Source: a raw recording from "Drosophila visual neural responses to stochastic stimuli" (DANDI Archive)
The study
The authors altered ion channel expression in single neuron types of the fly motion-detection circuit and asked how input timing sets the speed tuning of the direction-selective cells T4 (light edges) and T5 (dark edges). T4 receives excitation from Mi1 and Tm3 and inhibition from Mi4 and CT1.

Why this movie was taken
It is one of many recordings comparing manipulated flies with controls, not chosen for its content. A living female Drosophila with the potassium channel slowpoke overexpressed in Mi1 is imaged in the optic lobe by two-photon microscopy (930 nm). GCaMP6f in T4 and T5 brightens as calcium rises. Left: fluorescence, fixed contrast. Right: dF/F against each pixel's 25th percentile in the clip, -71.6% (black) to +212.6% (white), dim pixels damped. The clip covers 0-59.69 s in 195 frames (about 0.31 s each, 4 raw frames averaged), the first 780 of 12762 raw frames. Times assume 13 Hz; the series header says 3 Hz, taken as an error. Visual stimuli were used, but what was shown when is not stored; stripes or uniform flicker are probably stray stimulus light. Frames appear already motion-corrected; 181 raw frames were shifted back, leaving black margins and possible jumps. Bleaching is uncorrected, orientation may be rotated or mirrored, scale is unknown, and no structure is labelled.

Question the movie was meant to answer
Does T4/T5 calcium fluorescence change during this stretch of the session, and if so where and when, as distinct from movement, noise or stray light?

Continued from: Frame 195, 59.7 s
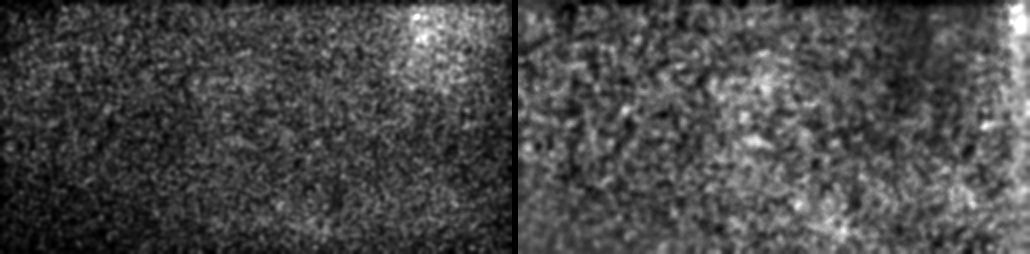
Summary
T4 and T5 compute the direction of light and dark edges. T4 compares the timing of Mi1 and Tm3 excitation with Mi4 and CT1 inhibition; extra slowpoke probably shortens Mi1's contribution. GCaMP6f reports only the T4/T5 output.

Most of the signal sits in one dense neuropil patch, which brightens at most by about 5-8%. Five calcium waves cross the dim neuropil around it. The first leaves the patch at 10.8 s and travels outward until about 13.5 s; a separate oblique chain glows at 14.2-14.8 s. A weaker outward wave runs from 22.8 to 24.3 s. The clearest wave runs inward, from near the far edge at 32.3 s past the patch by about 35.7 s. A brief inward wave reaches the patch at 46.5-47.4 s. A new outward wave begins at 58.8 s and is unfinished when the clip ends. Between waves the neuropil rests. Sequential recruitment of retinotopic columns, followed by GCaMP6f decay, explains such waves.

Stray light lifts the whole field, dark tissue included, with the first, third and fifth waves and drops with the second and fourth. Bright and dark edges alternating on the screen would do this, so those waves are probably T4 and T5 responses respectively.

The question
Yes. T4/T5 fluorescence changes in the dim neuropil, in travelling bands at 10.8-13.5, 22.8-24.3, 32.3-35.7, 46.2-47.4 and 58.8-59.7 s. The bands keep their order when the patch's movement is subtracted. A control fly has bursts within about a second of each, whose direction of travel reverses at the same point in the series, so noise, movement and focus drift are poor explanations and a shared stimulus is likely. The frames at 12.6, 24.0 and 46.8 s show bands; 36.6 s shows their absence. Not calcium: the field-wide steps in brightness (stray light), rises along the patch border such as at 15.7-16.0 s (displacement), the margin rim, and small standing processes near the far edge. Stimulus timing is missing, and one clip cannot show slowpoke's effect.

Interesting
1. Waves run outward, outward, inward, inward, outward. Opposite stimulus directions could drive different T4/T5 subtypes across the same columns. The reversal is convincing because the control fly shares it; its cause is inferred. Align the full recording to the stimulus record and map each pixel's direction preference.

2. The waves may alternate between T4 and T5, going by whether stray light rises or falls. In this fly the second, presumed T5, wave is weaker than the first. Confidence is moderate, since the screen was not recorded. Slowpoke in Mi1 should alter T4 but not T5 directly, so comparing bright-edge with dark-edge waves in the same fly, and in controls, would be an internal test.

3. The bright patch rises only slightly, by about 5-8%, near the time of the first four waves. Its processes may serve other columns, or a high baseline may hide small fractional rises. The rise is close to noise and low in confidence. Map receptive fields there, and co-express a calcium-independent red marker, which would also reveal focus drift.

